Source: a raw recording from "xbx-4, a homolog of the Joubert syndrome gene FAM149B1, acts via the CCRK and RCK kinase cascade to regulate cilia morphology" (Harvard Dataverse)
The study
The authors film GFP-tagged XBX-4 in sensory cilia of live worms, wild type or mutant for dyf-18, which encodes the worm CCRK kinase. The deposit holds movies of amphid and AWA cilia (head) and phasmid cilia (tail), with kymographs and particle velocities.

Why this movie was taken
It is one of several recordings of phasmid cilia in the dyf-18 mutant. The collection includes recordings used for kymographs and others filed as not moving or discarded, so movement should not be assumed. Grey is XBX-4::GFP, expressed from the xbx-4 promoter (promoter and tag order inferred from the file name); dendrites and tissue autofluorescence may also appear. Single plane, one channel (488 nm), 267 frames 0.301 s apart, 0 to 80.0 s; 512 x 512 px, 0.133 µm per pixel (about 68 µm across). No stimulus is recorded; age, immobilisation and body orientation are unknown. Light smoothing, fixed contrast with gamma 0.5 (brightest spots may clip), no bleach correction. The stack was probably motion-aligned before deposit, so shifting black borders and whole-image jumps or rotations can be artefacts.

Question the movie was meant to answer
Where is XBX-4::GFP in the phasmid cilia of a dyf-18 mutant, and does any of it move along them, in which direction and how fast?

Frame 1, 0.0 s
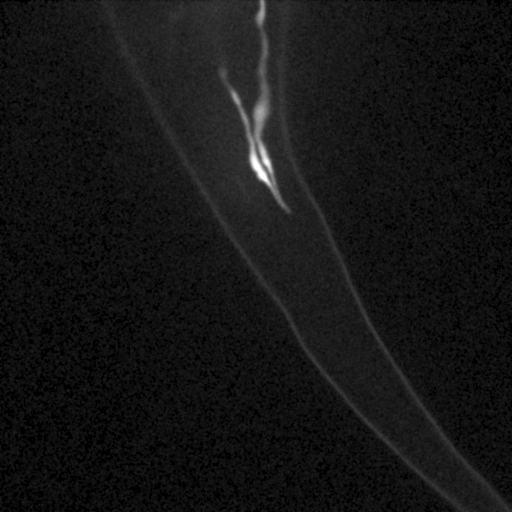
The cells here are most likely the paired phasmid sensory neurons, PHA and PHB, on one side of the tail. Their dendrites run back from cell bodies outside the field, and each ends in a cilium lying in a channel formed by glia-like sheath and socket cells. In wild-type phasmid cilia, kinesin-II and OSM-3 carry intraflagellar transport (IFT) trains outward together along the doublet-microtubule middle segment, at about 0.7 µm/s. OSM-3 continues alone along the singlet distal segment at about 1.2 µm/s, and dynein returns the trains. Loss of DYF-18 lengthens rod-like sensory cilia in other worm neurons (PMC9391949), so the experiment asks whether XBX-4 still enters cilia and travels in them without it.

In this mutant, XBX-4::GFP is clearly in both endings. Two dendrites, one thick and swollen before its ending, the other thin and fading anteriorly, probably as it leaves the focal plane, converge on two bright pools pointing toward the tail tip. Each pool is about 3 to 4 µm long, and beyond it the cell narrows abruptly to a dimmer process that tapers for another 5 to 6 µm; these processes merge optically before their tips. The brighter pool is about 0.9 µm across against 0.6 µm for the process beyond. PHA and PHB cilia are about 8 µm long with a roughly 1 µm periciliary compartment at the base (PMC11043347), so the pools probably include the ciliary base and perhaps the proximal cilium, while the thin processes are ciliary. The dendritic signal suggests a substantial non-ciliary pool. One frame cannot show whether any of it is moving.

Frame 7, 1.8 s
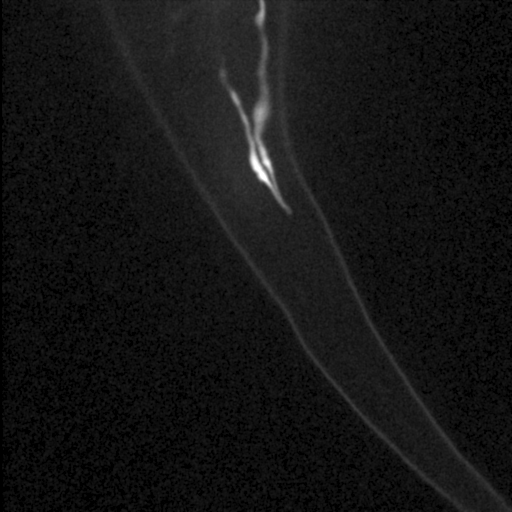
Both phasmid cilia keep essentially the same XBX-4 distribution over these 1.8 s: a concentrated proximal pool, a dimmer distal part reaching the same point, and dendritic swellings that stay in place. At wild-type speeds, an IFT train would advance about 1.3 µm along the middle segment or 2.2 µm along the distal segment in this time. That is far enough to see, yet no separate XBX-4 spot can be followed in either direction.

This does not show that IFT has stopped, because IFT itself is not labelled. Most XBX-4 may be anchored or diffusing, or it may enter and leave at balanced rates. Small moving loads could also be hidden by the bright, possibly clipped pool or by the overlap of the two cilia distally. The slightly altered visibility of the thin dendrite's anterior end is probably a focus change, rather than transport.

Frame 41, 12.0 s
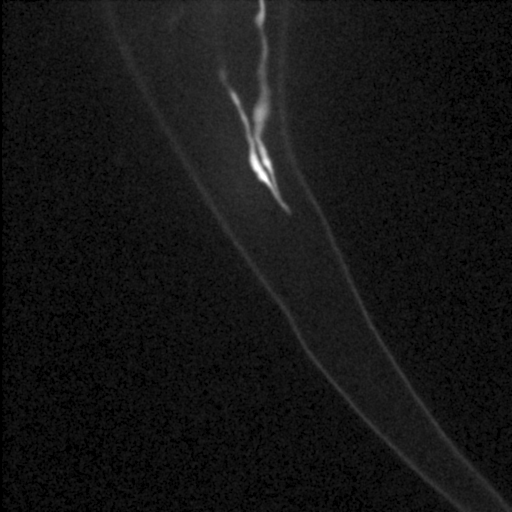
Both phasmid cilia hold XBX-4 in the same steady pattern for another 10 s, with no net build-up at the tips and no draining of the proximal pool. This is a stronger test than the first interval: at wild-type anterograde speeds, a train could cover the roughly 9 to 10 µm from the start of the bright region to the visible tip in about 8 to 13 s. The pattern has therefore held for about one outward transit, so any entry and exit must be nearly balanced, or most of the protein is retained.

The dendritic swellings also stay in place. They are probably local widenings or stationary accumulations of XBX-4 rather than moving carriers, which at about 1 µm/s would have travelled some 10 µm.

Followed every 0.3 s along the thin distal part, XBX-4 shows no clear outward or inward stream. Regular loads about 15% brighter than their surroundings should have stood out there; weaker or rarer ones would not. The slight softening of the thin dendrite's anterior end and the tail outline fits a small focus drift.

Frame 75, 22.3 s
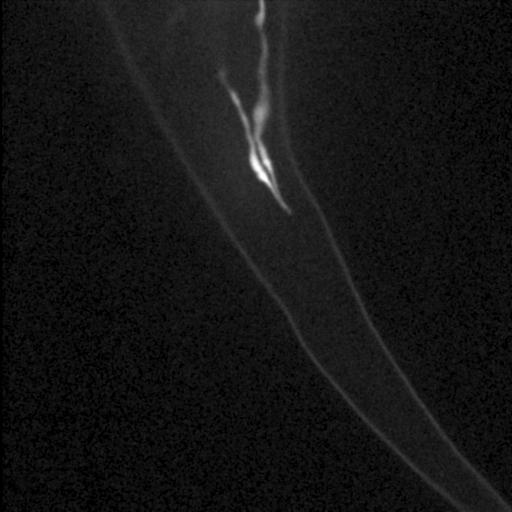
XBX-4 keeps its distribution in both phasmid cilia for another 10 s: the proximal pools, the dimmer distal part and its end point, and the dendritic swellings all stay in place. The pattern has now lasted about 22 s, enough for about two outward transits from the start of the bright region to the tip at wild-type anterograde speeds. That strengthens the case for a retained or balanced pool, with no sign of slow tip accumulation.

The uneven bright stretches within the proximal pool also persist, so they are probably fixed features, such as local differences in binding, width or overlap, rather than passing trains. XBX-4 signal is now roughly 5 to 10% dimmer in most places, in the pools and the dendritic swellings alike. A shared loss points to focus drift or bleaching rather than XBX-4 leaving the cilia.

No outward-moving load stands out when the distal part is followed every 0.3 s, though faint or rare trains could still go unseen. This movie alone cannot attribute the stability to loss of DYF-18.

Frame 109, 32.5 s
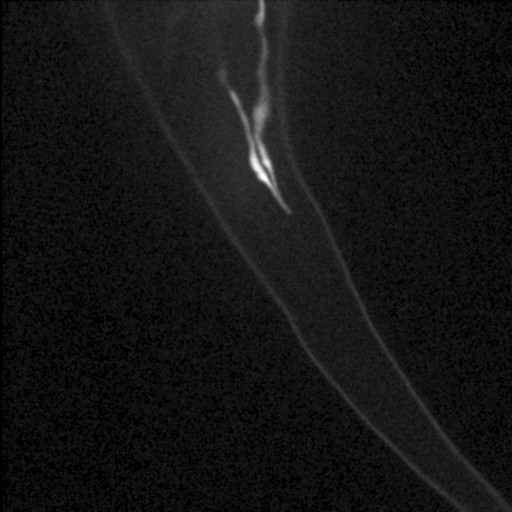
XBX-4 shows no net redistribution in either phasmid cilium over these 10 s. The proximal pools, the dimmer distal part with its end point, and the dendritic swellings all stay in place, and no spot can be followed in either direction.

The brightest part of the proximal pool is again slightly dimmer, with no matching gain in the distal part or the dendrites, so bleaching or defocus is more likely than XBX-4 moving outward or back. The thin dendrite's anterior end becomes rounder and more diffuse while the tail outline also softens. A shared focus change explains both better than a local build-up of XBX-4 in that dendrite.

With less of the pool near saturation, its uneven bright stretches are still in the same places, supporting fixed structure or local retention. A steady profile still cannot separate anchored protein from balanced exchange, and sparse IFT-borne XBX-4 remains possible.

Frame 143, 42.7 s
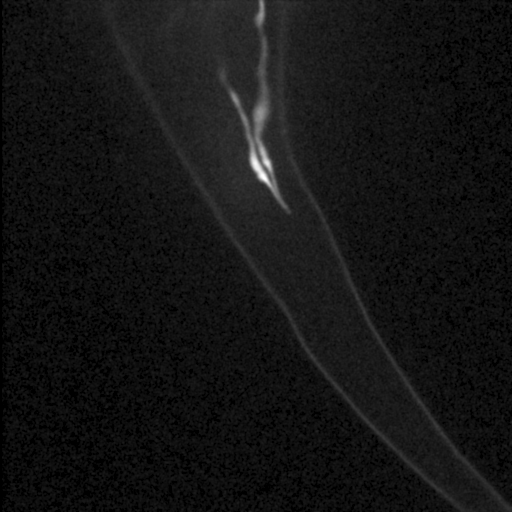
XBX-4 stays in the same steady pattern in both phasmid cilia, now for nearly 43 s, or roughly three to five outward transits at wild-type anterograde speeds. The proximal pools, the dimmer distal part and the dendritic swellings hold their places. All have faded together, the pools and the dendritic swelling by about 20% since the start, so the fading does not report XBX-4 moving between compartments.

This duration also bears on diffusion. A freely diffusing soluble protein would probably even out its concentration over 8 µm within seconds to tens of seconds. The lasting proximal excess therefore suggests binding or continual resupply there, unless the wider proximal compartment (about 0.9 µm against 0.6 µm distally) and the overlap of the two cells simply put more protein in the light path.

The rounded anterior end of the thin dendrite now looks more drawn out and continuous with the rest of the process, while the tail outline also changes slightly. This supports the earlier focus explanation over a local XBX-4 accumulation. Followed every 0.3 s, the distal part shows no outward stream of XBX-4; faint or sparse loads remain possible.

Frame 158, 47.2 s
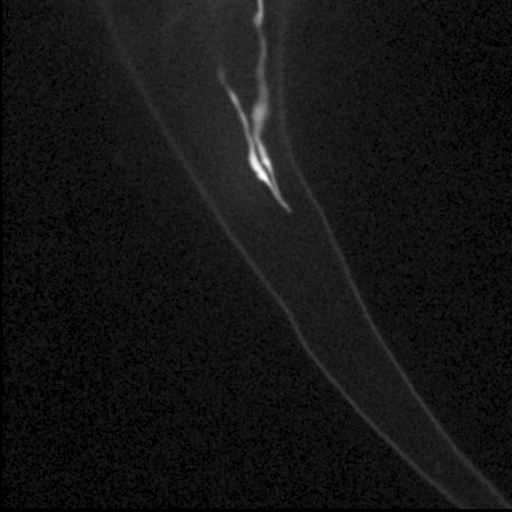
XBX-4 does not visibly redistribute in either phasmid cilium over these 4.5 s. The proximal pools, the dimmer distal part and the dendritic swellings keep their places relative to one another, and the small shift at the ciliary tips is shared with the tail outline, so it is not growth or bending of the cilia.

This interval tests for transport more closely, with views only 0.6 to 0.9 s apart. A wild-type train would advance about 0.4 to 0.6 µm between views in the middle segment and 0.7 to 1.1 µm in the distal segment, yet no XBX-4 spot makes such steps outward or back. Large, bright XBX-4 loads therefore become less likely, especially in the dimmer distal part. Faint loads could still be lost in noise or against the proximal pool.

The proximal pool does not dim further, so focus probably contributed to its earlier dimming alongside any bleaching.

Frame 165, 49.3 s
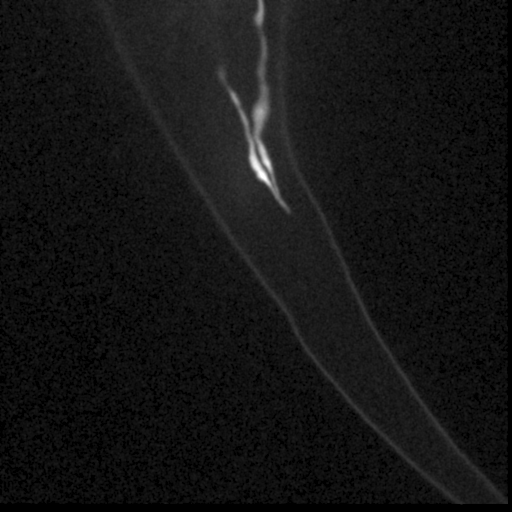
XBX-4 keeps its overall distribution in both phasmid cilia over these 2.1 s, with the proximal pools, dimmer distal part and dendritic swellings all in place. Views here are mostly 0.3 s apart. A wild-type train would advance only about 0.2 µm between them in the middle segment, or 0.36 µm in the distal segment, so a bright load should stay traceable as it covered 1.5 to 2.5 µm. None can be followed, which weakens the case for large mobile XBX-4 loads but not for faint ones.

The compact spot in the less bright cilium's proximal pool looks less distinct by 49.3 s, yet it is no dimmer: the stretch just proximal to it has brightened instead. In the last 0.3 s the thicker dendrite's swelling and the thin dendrite's anterior end also brighten by about 15 to 20%, while the distal part does not. The tail is shifting at the same time. A change so sudden and spread over two cells is probably a focus or tilt change caused by the worm moving, not XBX-4 redistributing within one cilium.

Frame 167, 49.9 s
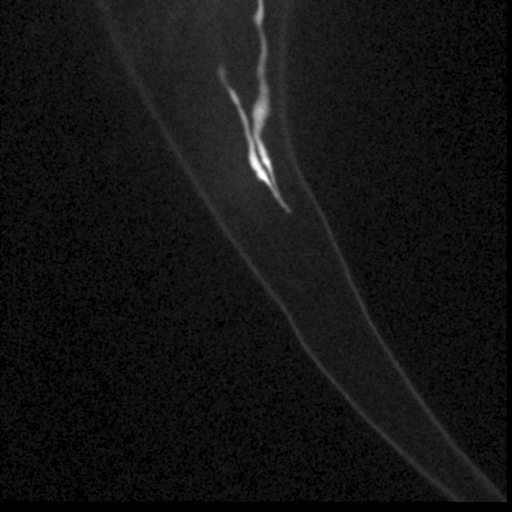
Both phasmid neurons brighten abruptly along their dendrites and proximal pools over these 0.6 s, as the tail shifts again. XBX-4 signal rises by about a quarter in the thicker dendrite's swelling and about a fifth in the thin dendrite's anterior end, and by roughly 5 to 15% in the two pools, while the dim distal part does not change. The compact spot in the less bright cilium gains brightness in place; no load approaches it from the dendrite or returns to it from the distal part.

Import or IFT could not do this. At wild-type speeds a train would cover only about 0.4 µm of middle segment in this time, and transport would not brighten separate stretches of two dendrites together. The worm's movement has probably brought the dendrites and pools into better focus, the dendrites most because they lie at a different depth from the distal cilia.

The pools return to nearly their brightness at 0.0 s. Their earlier fading was therefore largely a reversible focus effect, with less bleaching and no need for XBX-4 to have left. The distal end point and the swellings keep their places, so there is still no evidence of net transport.

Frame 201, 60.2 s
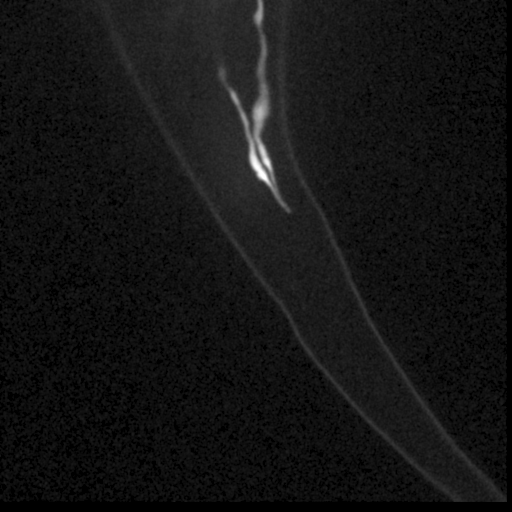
XBX-4 remains in the same steady pattern in both phasmid cilia for another 10 s, now about 60 s in all, or roughly four to eight outward transits at wild-type anterograde speeds. The proximal pools, the distal end point and the dendritic swellings keep their places, and the dendrites stay as bright as they became at the refocusing.

One faint XBX-4 brightening may move outward along the shared distal part between about 55.6 and 58.6 s, covering roughly 2.5 µm at about 0.85 µm/s. That speed would suit IFT, but the brightening is only about 10 to 13% above its surroundings, little over twice the noise, and it is isolated. It is a candidate load, not an established one, and cannot be assigned to either cilium.

The compact bright spot in the less bright cilium's proximal pool is still present, slightly softer, which further supports a lasting local feature. The distal end point holds to within about 0.1 µm and gives no sign of ciliary growth or shrinkage, but it marks where XBX-4 becomes undetectable, not necessarily where the microtubules end. Any length change caused by losing DYF-18 would probably have arisen well before this recording.

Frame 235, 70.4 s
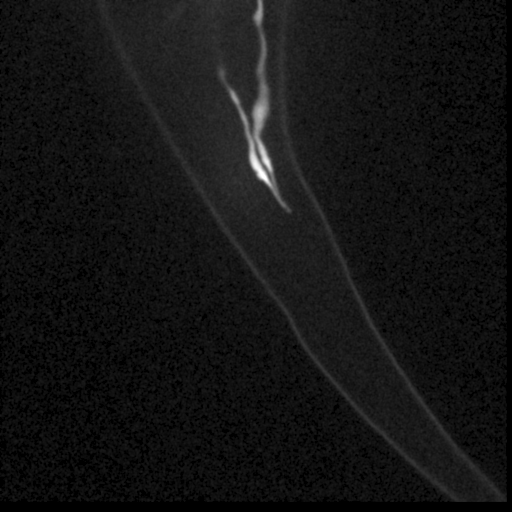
XBX-4 holds the same distribution in both phasmid cilia for another 10 s, now about 70 s or roughly five to nine outward transits at wild-type anterograde speeds. The distal end point and dendritic swellings stay in place. The distal part shows another weak outward tendency, near 61 to 64 s, but it is too faint and short to count as a followed load.

The proximal pools look slightly dimmer, again without a gain toward the tips or in the dendrites, so bleaching or focus is likelier than XBX-4 leaving. Because the whole field is illuminated, such dimming cannot reveal whether XBX-4 is exchanging; that would need local bleaching and recovery.

With less clipping, the brighter cilium's strongest signal lies at the distal end of its proximal pool, just before the cell narrows to the thin process. The less bright cilium's compact spot sits at the same place in its own pool. The simplest reading is that XBX-4 is concentrated at or near the ciliary base, where the broad dendrite end gives way to the axoneme. Enrichment in the middle segment, or a locally wider cell, remains possible because no marker identifies the base.

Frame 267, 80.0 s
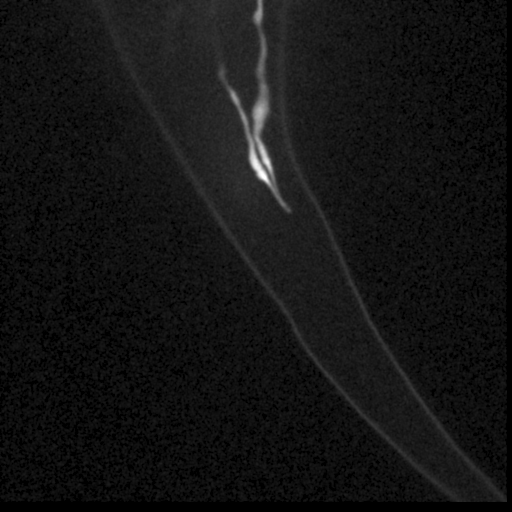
XBX-4 ends the recording distributed as it began in both phasmid cilia: concentrated proximally, dimmer toward a fixed distal end point, with the dendritic swellings in place. Over 80 s, or about six to ten outward transits at wild-type anterograde speeds, it shows no net shift toward or away from the tips.

The brighter cilium's pool dims slightly further but is still strongest toward its distal end, so that enrichment was not a one-frame effect. The dendrites and the less bright pool have also faded by about 10 to 15% since the refocusing at 49.9 s, so bleaching and focus drift remain the likely causes. No outward movement stands out in this last interval.

In this dyf-18 mutant, then, XBX-4 still reaches the cilia, and most of it is probably retained or exchanging in balance. Followed every 0.3 s, the distal part shows no regular stream and only a faint candidate load or two. In a wild-type phasmid recording of the same reporter, XBX-4 moves outward repeatedly at about 0.8 µm/s, and another dyf-18 recording shows slower outward movement, about 0.3 µm/s. The quiet cilia here may therefore be one animal's outcome or a detection limit rather than a fixed effect of losing DYF-18.

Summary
PHA and PHB are probably the two phasmid neurons seen here. Each dendrite carries XBX-4 to a cilium at its end, where in wild-type worms kinesin-2 motors and dynein move IFT trains out and back. In this dyf-18 mutant, both endings already contain XBX-4 at 0.0 s, concentrated in a proximal pool 3 to 4 µm long and continuing into a thin, dimmer process for another 5 to 6 µm. The pools are probably at or near the ciliary base and the thin processes are ciliary. The dendrites also hold XBX-4, so a non-ciliary pool exists.

This distribution lasts to 80.0 s, or about six to ten outward transits at wild-type speeds. The tips do not accumulate XBX-4, the proximal pools do not empty into another region, and the dendritic swellings stay in place. Most XBX-4 is therefore probably retained or exchanging in balance. The pools and dendritic swellings fade together by up to about 20% until about 43 s. Between about 49.0 and 49.9 s the worm shifts and the dendrites and pools brighten abruptly, the thicker dendrite's swelling by nearly half, while the distal part does not. This is probably refocusing, so the earlier fading was largely a focus effect; slower fading follows.

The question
The movie answers where XBX-4 is: in both dyf-18 cilia, strongest proximally, weaker distally, and also in the dendrites. The frames at 0.0, 22.3, 47.2 and 80.0 s show this, so DYF-18 is not strictly required for ciliary entry, assuming the genotype is as labelled.

It does not establish movement. Followed every 0.3 s, the thin distal part shows no regular stream in either direction; regular outward loads about 15% above local signal should have been found. One faint brightening may move outward at about 0.85 µm/s between 55.6 and 58.6 s, but it is close to the noise. By the same measure, XBX-4 in a wild-type phasmid recording moves outward at about 0.8 µm/s, and in another dyf-18 recording at about 0.3 µm/s. Transport is therefore not abolished in every dyf-18 animal, and with so few worms these speeds are not a genotype comparison. IFT is unlabelled, so stopped IFT cannot be inferred.

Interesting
1. The brighter cilium seems to join the thinner dendrite, while the thicker dendrite leads to the dimmer cilium. PHA and PHB could differ in import or retention of XBX-4. Confidence is low, because depth and crossing could mislead. Cell-specific markers and z-stacks would test it.

2. In both cells the strongest XBX-4 signal lies at the distal end of the pool, just before the abrupt narrowing; wild-type recordings also show a bright bulb there. XBX-4 may be concentrated at the ciliary base, and this may not depend on DYF-18. Confidence in the pattern is moderate to high; confidence in its location is low to moderate, and enrichment in the middle segment is not excluded. Transition-zone and tubulin markers, with a membrane marker to correct for width, would help.

3. The thicker dendrite has a lasting swelling 4 to 5 µm before the bright region, about 14 µm from the ciliary tip. Wild-type phasmid cilia are about 8 µm long (PMC11043347), so it is more likely a dendritic varicosity than a ciliary base, although dyf-18 cilia can be elongated (PMC9391949). Confidence in the swelling is high and in its identity moderate. Basal-body and membrane markers in dyf-18 and wild type would settle it.

